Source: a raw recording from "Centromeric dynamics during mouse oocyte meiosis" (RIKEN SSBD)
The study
Confocal time-lapses of live mouse oocytes in meiosis, on SUMO, PIAS ligases, Sgo2 and PP2A at centromeres, and on centromeric cohesion.

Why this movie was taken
It is one of a set with tagged SUMO2 or SUMO3, in conjugatable (gg) or non-conjugatable (ga) form, or UBC9, the SUMO-conjugating enzyme. Going by the folder name, this oocyte expresses SUMO3 ga, which should not be attachable to target proteins. Green is the tagged SUMO; magenta is not named for this set and is probably H2B-mCherry (chromosomes). Each frame is a maximum projection of 10 planes 2.7 µm apart, so depth is lost. There are 15 frames, about 9.41 min apart, from 0 to 131.7 min; 0.085 µm per pixel, field 30 µm. The meiotic stage at the start is not recorded. This is one of two recordings from the session, probably consecutive parts. Whole-field jumps are probably microscope re-centring. Images are smoothed, gamma 0.8, with one fixed contrast per channel for this movie, so a weak channel can show mostly background; bleaching is uncorrected. The recording was not chosen for its content and may be uneventful.
Question the movie was meant to answer (inferred): where is non-conjugatable SUMO3 found in the oocyte relative to the chromosomes, and does this change over time?

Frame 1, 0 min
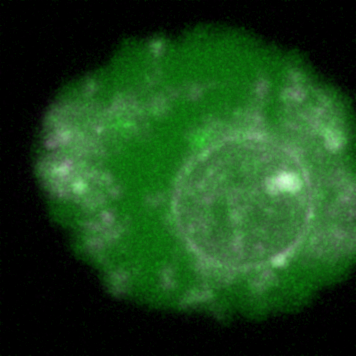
A mouse oocyte waits in prophase I with its chromosomes inside a large nucleus, the germinal vesicle. On resuming meiosis it dissolves the nuclear envelope, builds a spindle and separates homologous chromosomes, while Sgo2 and PP2A protect centromeric cohesin. UBC9, aided by PIAS ligases, joins SUMO to target proteins through SUMO's C-terminal di-glycine. The ga form should not be joined, so it tests which SUMO locations require conjugation; any that persist could reflect free SUMO or non-covalent binding.

Here tagged SUMO3 ga fills a body about 25 to 28 µm across. That is the size of the germinal vesicle, since mouse oocytes are 70–80 µm wide and their nuclei 25–30 µm (PMC11503394); the surrounding cytoplasm is near background. The round body inside it, about 11.5 µm across, is then the nucleolus. Its continuous rim, clear in the second channel, is probably H2B-marked chromatin wrapped around it, as in fully grown oocytes preparing to resume meiosis, and further chromatin lies in clumps near the nuclear edge. SUMO3 ga is enriched over these clumps and more weakly at the rim, on top of an even pool in the nucleoplasm. In other mouse oocytes with a chromatin-rimmed nucleolus, SUMO also concentrates along the heterochromatin rim (PMC9194678). One compact body projected over the nucleolus is brightest in both channels: perhaps dense heterochromatin or a nuclear body holding SUMO without conjugation. Condensed chromosomes and a spindle-like array are absent, so breakdown of the nucleus has not begun.

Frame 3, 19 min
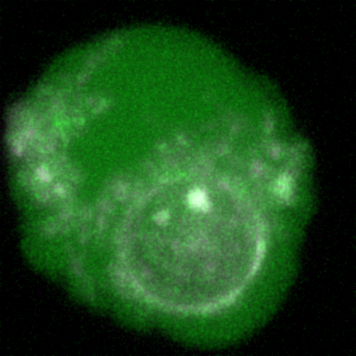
The oocyte is still arrested with an intact germinal vesicle. SUMO3 ga holds the same level in the nucleoplasm for 19 min and stays near background outside the nucleus, so the envelope is still keeping the protein in. The nucleolus keeps its chromatin rim and its diameter of about 11.5 µm, and no chromosomes are individualising.

The nucleus is not still, however. Between 9 and 19 min the nucleolus comes to lie closer to one side of the nuclear edge. A second, smaller body bright in both channels, faint at 9 min, is clear by 19 min, and it and the large body shift across the nucleolus in a similar direction by about 3 µm. Both probably sit on the nucleolar surface and travel with it as the nucleolus, or the whole nucleus, rolls; cytoplasmic actin and microtubules can stir the nucleus this way, but neither is labelled. Their shared H2B and SUMO3 ga signals suggest chromatin, or bodies attached to it, retaining SUMO non-covalently.

A broad chromatin-poor region of nucleoplasm now lies opposite the nucleolus. SUMO3 ga fills it evenly, as expected of free protein, while it remains stronger over the chromatin clumps along the nuclear edge.

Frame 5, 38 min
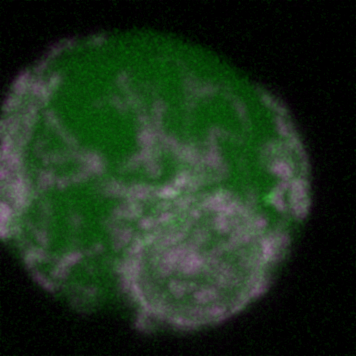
The oocyte begins germinal vesicle breakdown between 28 and 38 min: its envelope starts to leak and its chromatin starts to reorganise. SUMO3 ga stays steady in the nucleus up to 28 min, then by 38 min its diffuse pool falls by about 40% and its signal over chromatin by nearly half, while the signal outside the nucleus rises from background for the first time. Loss inside with gain outside fits escape into the much larger cytoplasm, and so abrupt a drop is not bleaching. The nucleus keeps a sharp edge and almost its full area, so the envelope is probably permeable rather than collapsed. In mouse oocytes permeability does rise before the envelope visibly disintegrates (PMC11503394).

The chromatin, probably marked by H2B, opens from clumps into strands that cross the nucleoplasm and a layer along the nuclear edge, the start of condensation. Its total signal barely changes, so it is rearranged rather than lost. The rim around the nucleolus survives, most clearly on its outer side.

The bright body over the nucleolus is no longer recognisable in either channel, and broader patches of chromatin lie there instead. It may have dispersed as meiosis resumed, or rotated out of view. A small SUMO3 ga spot with little H2B stands out near the nuclear edge.

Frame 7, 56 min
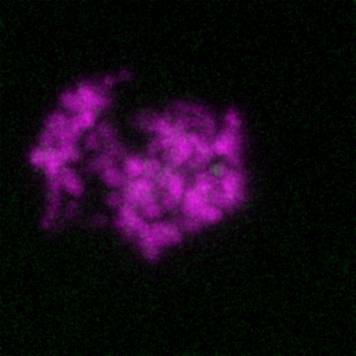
The oocyte completes germinal vesicle breakdown and draws its chromatin together. By 47 min the nuclear outline and the diffuse pool of SUMO3 ga inside it are gone, and the signal outside has about doubled since 38 min, as expected when a nuclear protein mixes into the cytoplasm.

Not all SUMO3 ga leaves with that pool. At 47 min the chromatin still carries roughly 4.5 times the signal of its immediate surroundings, strongest beside the nucleolus, and by 56 min about 3 times. Because free protein has already dispersed, this remainder is probably held on chromatin non-covalently, or by a little conjugation that the mutation does not block, and is released more slowly. One small spot in an H2B-poor gap persists at 47 and 56 min at a similar place in the mass.

The nucleolus comes apart in two steps: at 47 min a thick chromatin ring surrounds a dim core only about 4 µm wide, and by 56 min no ring is recognisable. The chromatin contracts away from the former nuclear edge, from about 26 µm at 38 min to 21 and then 18.5 µm across, and begins to break into thick lumps. H2B brightens on average while its total stays level, so the same chromatin is being packed into less space.

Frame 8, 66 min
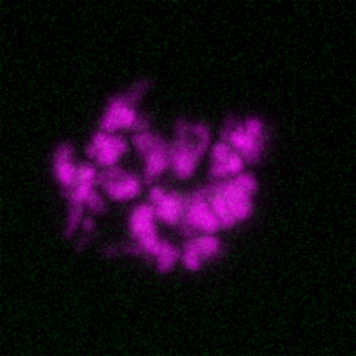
The oocyte is condensing its chromosomes in early prometaphase: between 56 and 66 min the lumpy chromatin mass resolves into separate, smooth-edged bodies about 3 µm across. More than a dozen are countable, compatible with the 20 bivalents of a mouse oocyte once overlap in projection is allowed for. This confirms that the second channel follows chromatin, so it is probably H2B. With the envelope gone since about 47 min, condensin can compact each bivalent while microtubules gain access to it; neither is labelled here.

The bivalents are still scattered over about 18 µm, without a metaphase plate, and a few keep thin fuzzy extensions that have not yet been drawn in.

SUMO3 ga is now very faint but not absent from them. The bivalents carry about twice the signal of their immediate surroundings, down from about three times at 56 min, and unevenly, with some bodies stronger than others. Bleed-through from H2B is an unlikely source, because H2B stays bright as this signal falls. The small spot seen at 56 min has gone, and no discrete centromeric dots stand out. The chromosomes are therefore still shedding SUMO3 ga that outlasted envelope breakdown, consistent with weak binding that conjugation does not stabilise.

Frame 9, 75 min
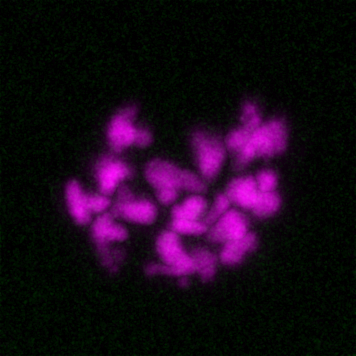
The oocyte continues early prometaphase by compacting and individualising its bivalents. The fused mass on one flank at 66 min has opened into separate lobed bodies by 75 min, gaps between neighbours are cleaner, and several fuzzy extensions have shortened. H2B brightens within many bodies, as expected if condensin packs the same chromatin more tightly, although rotation in depth also alters how a bivalent projects. Some now look V-shaped or two-lobed, consistent with homologues held together by chiasmata.

The bivalents have not congressed: the group still spans about 18–19 µm. Most have drifted the same way by roughly 1–3 µm, but by unequal amounts, so local rearrangement accompanies any whole-group shift. In other mouse oocytes, growing microtubules push and sort bivalents at this stage, before stable kinetochore attachment; that is probably happening here, but microtubules are unlabelled.

SUMO3 ga continues to leave the bivalents, from about 2 to 1.7 times their immediate surroundings, and the remainder is patchy, without discrete centromeric foci. Further condensation has therefore not recruited it; the chromosomes are losing what they still held.

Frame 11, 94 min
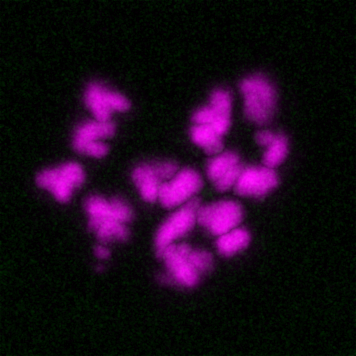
The oocyte is spreading and separating its bivalents rather than gathering them onto a plate, so it remains in prometaphase I. The H2B-marked group widens from about 19 to 21 µm, mostly by 85 min, and lengthens from about 16 to 18 µm, mostly afterwards. Bivalents on the far flanks move outward by a few micrometres, while those at the opposite end stay nearly in place. Two clusters come apart, and one freed body now overlaps a neighbour; an inner bivalent joins the outer group, leaving a clear gap.

Unequal, outward movement argues against a simple whole-group drift. In other mouse oocytes, bivalents move along the surface of a ball-shaped spindle to the rim of its future equator, forming the prometaphase belt (PMC12457643). A growing microtubule mass is probably the driver here, though the spindle is unlabelled, no complete belt is visible, and rotation could add to the spread.

The bivalents' lobes and notches are sharper. SUMO3 ga on them fades further, to about 1.5 times their immediate surroundings, and shows no centromeric dots even on well-separated ones.

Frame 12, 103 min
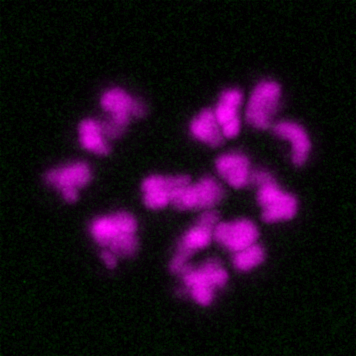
The oocyte is still in prometaphase I, pushing its bivalents slightly farther apart and reorienting them individually. The H2B-marked group grows only about 1 µm each way, to roughly 22 by 19 µm, and there is still no plate. Much of the motion is a shared drift, with four neighbouring bodies at one end travelling together by nearly 2 µm, so cell movement or a common microtubule mass could carry them.

Local changes exceed that drift. One flank bivalent moves about 2.5 µm away from its inner neighbour, trailing a faint arm towards it, while the next one along moves outward and unfolds from a hook into a longer arc. A fused cluster nearby resolves into two bodies. An elongated bivalent now has a bright centre with thin, dimmer arms. Microtubules pulling or pushing on chiasma-linked homologues probably cause this, but rotation in depth could produce the same shapes.

SUMO3 ga over the bivalents is down to about 1.3 times their immediate surroundings and follows the H2B pattern only weakly, so most of the chromatin-held protein has now been released. Newly exposed bivalent ends carry no visible dots.

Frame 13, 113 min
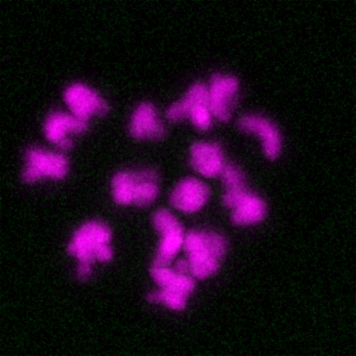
The oocyte remains in prometaphase I, but the outward spreading of its bivalents has nearly stalled while they keep rearranging. The H2B-marked group still spans about 22 by 20 µm, without a plate. Most bodies shift the same way by 2–3 µm, which could be cell drift or re-centring, so only the differences count as chromosome movement.

Against that shift, the fused central bar splits into a two-lobed body and a compact round one, about 1.5 µm farther apart, so it was probably two bivalents overlapping or touching. A body on the edge of the group apparently leaves its neighbour by about 2.5 µm, crossing the open gap. Elsewhere two bodies now overlap, and the elongated bivalent beside them straightens. Such exchange of neighbours without net expansion fits microtubules moving bivalents individually, probably before stable biorientation, although rotation in depth could mimic some of these changes.

SUMO3 ga over the bivalents stays only slightly above its surroundings, by about 1.3 times, with no visible dots even on newly isolated ones.

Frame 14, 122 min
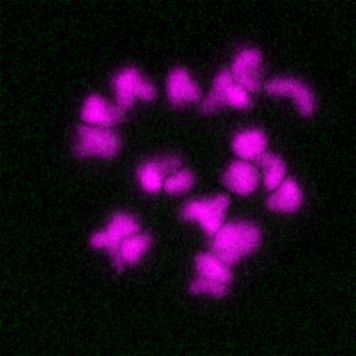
The oocyte remains in prometaphase I, but its bivalents now vacate much of the group's interior for its edge, which suggests an early, incomplete belt. The bivalents share a shift of about 3.5 µm, probably cell drift or re-centring. Beyond that, the compact round bivalent moves another 1 µm or so outward to join a flank group, and an isolated bivalent moves outward into the arc along one side. The H2B-marked group narrows to about 20.5 µm and lengthens to 21.5 µm, so it is reshaping rather than expanding. Microtubules probably drive this, though a tilt in depth could contribute and at least two bodies remain inside.

The elongated flank body and a two-lobed inner one now show narrow clefts. These could be overlapping bivalents coming apart or homologues stretched across chiasmata; anaphase is very unlikely this soon after envelope breakdown and without a plate. Another long bivalent folds into a three-pointed shape, probably by reorienting.

SUMO3 ga over the bivalents is barely above its surroundings, by about 1.2 times, and no dots appear beside these clefts.

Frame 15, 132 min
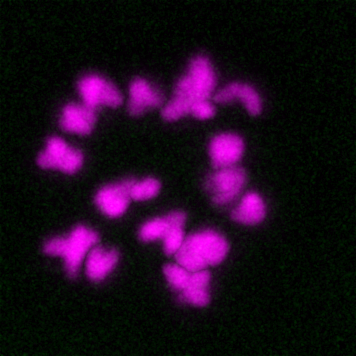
The oocyte ends the recording in prometaphase I, with its bivalents clearing more of the interior to form a looser, still incomplete ring. The bivalents share a drift of about 3 µm; relative to it, two round ones move 1–1.5 µm outward onto one flank, where a slender neighbour now apparently overlaps one of them. The arc-shaped bivalent moves inward, narrowing the group to about 19.5 µm while its length stays near 21.5 µm. Microtubules probably carry bivalents to a common surface, although two inner groups remain and there is no plate.

The flank body's cleft becomes a gap as one part moves toward another neighbour, which favours two overlapping bivalents. The inner lobes separate slightly but stay bridged, so a single bivalent stretched across a chiasma remains possible.

SUMO3 ga has almost evened out: it is about 1.2 times its surroundings over the bivalents but no longer follows their H2B pattern, and appears as a faint diffuse zone around them. Most of the early nuclear signal was therefore free protein, while a chromatin-held part drained away over more than 80 min after envelope breakdown, leaving no detectable centromeric enrichment.

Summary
A prophase I mouse oocyte keeps its chromatin in the germinal vesicle, much of it around a large nucleolus. To divide, it dissolves the envelope, condenses its bivalents and moves them with microtubules. Until 28 min this nucleus, about 25 to 28 µm across, holds abundant SUMO3 ga in the nucleoplasm and over chromatin, around an 11.5 µm nucleolus with a chromatin rim. Between 28 and 38 min the envelope begins to leak: nuclear SUMO3 ga falls by about 40% while the signal outside rises, and the chromatin opens into strands. By 47 min the nuclear outline and diffuse pool are gone and the nucleolar core has shrunk; by 56 min the nucleolus is unrecognisable. The chromatin, probably marked by H2B, contracts to about 18 µm and resolves by 66 min into separate bivalents, sharper by 75 min. From 75 to 113 min the bivalents spread to about 22 by 20 µm. By 132 min they have cleared much of the interior, forming an incomplete ring without a metaphase plate. Unlabelled microtubules probably drive this. A second recording (SUMO3ga_1_L11) opens with an almost identical arrangement of bivalents, so it is probably the same oocyte; there the bivalents reach a plate and divide about 8 h later.

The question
Partly answered. Before envelope breakdown SUMO3 ga is nuclear: mainly diffuse, enriched over chromatin, and brightest in a body over the nucleolus; the cytoplasm is near background. On breakdown the diffuse pool disperses by 47 min. A chromatin-held part leaves more slowly: about 4.5 times its immediate surroundings at 47 min, 3 at 56, 2 at 66, 1.5 at 94 and 1.2 at 132 min, when it no longer follows the H2B pattern. H2B stays bright throughout, so bleed-through does not explain the early excess. The other oocyte of the same set (SUMO3ga_2_L5) shows the same loss. No discrete centromeric dots are detectable on the bivalents.

Whether this loss is due to blocked conjugation is open. Conjugatable SUMO2 in the same session (SUMO2gg_1_L25) stays on chromosomes, with bright foci, so such foci can be detected. Two conjugatable SUMO3 oocytes show only weak chromosome signal in prometaphase (about 1.1 to 1.5 times surroundings), close to SUMO3 ga, and clear enrichment (above 2 times) only late in their recordings, where SUMO3 ga in the probable continuation stays near 1.1. There is no centromere marker or measure of expression, and each movie has its own contrast. Stable binding may need conjugation, but in prometaphase the difference for SUMO3 is not shown.

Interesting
1. SUMO3 ga is concentrated in the nucleus although it should not be conjugated and is probably small enough to cross pores. The nucleus may retain it through non-covalent SUMO-binding partners, or import it. I am confident of the enrichment, not of the cause. Photobleaching recovery, a SUMO-interaction-defective mutant and a tag-only control would test this.

2. Part of the SUMO3 ga outlasts the envelope on chromatin and decays over tens of minutes. In other mouse oocytes SUMO enriches along the heterochromatin rim of the nucleolus (PMC9194678), so the ga form may bind there non-covalently and be released as chromosomes condense; residual conjugation is another possibility. Confidence in the decay is high, in the mechanism low. A small spot persisting from about 38 to 56 min, in an H2B-poor gap, could be a dissolving nuclear body. UBC9 inhibition, and staining for centromeric heterochromatin and nuclear-body proteins, would help.

3. Bivalents clear the centre before any plate forms, at 113 to 132 min. This is probably an early prometaphase belt, known from other mouse oocytes (PMC12457643); the ring is fuller at the start of the probable continuation. I am moderately confident, since tilt could contribute. Imaging tubulin and kinetochores in 3D, with and without nocodazole, would test it.

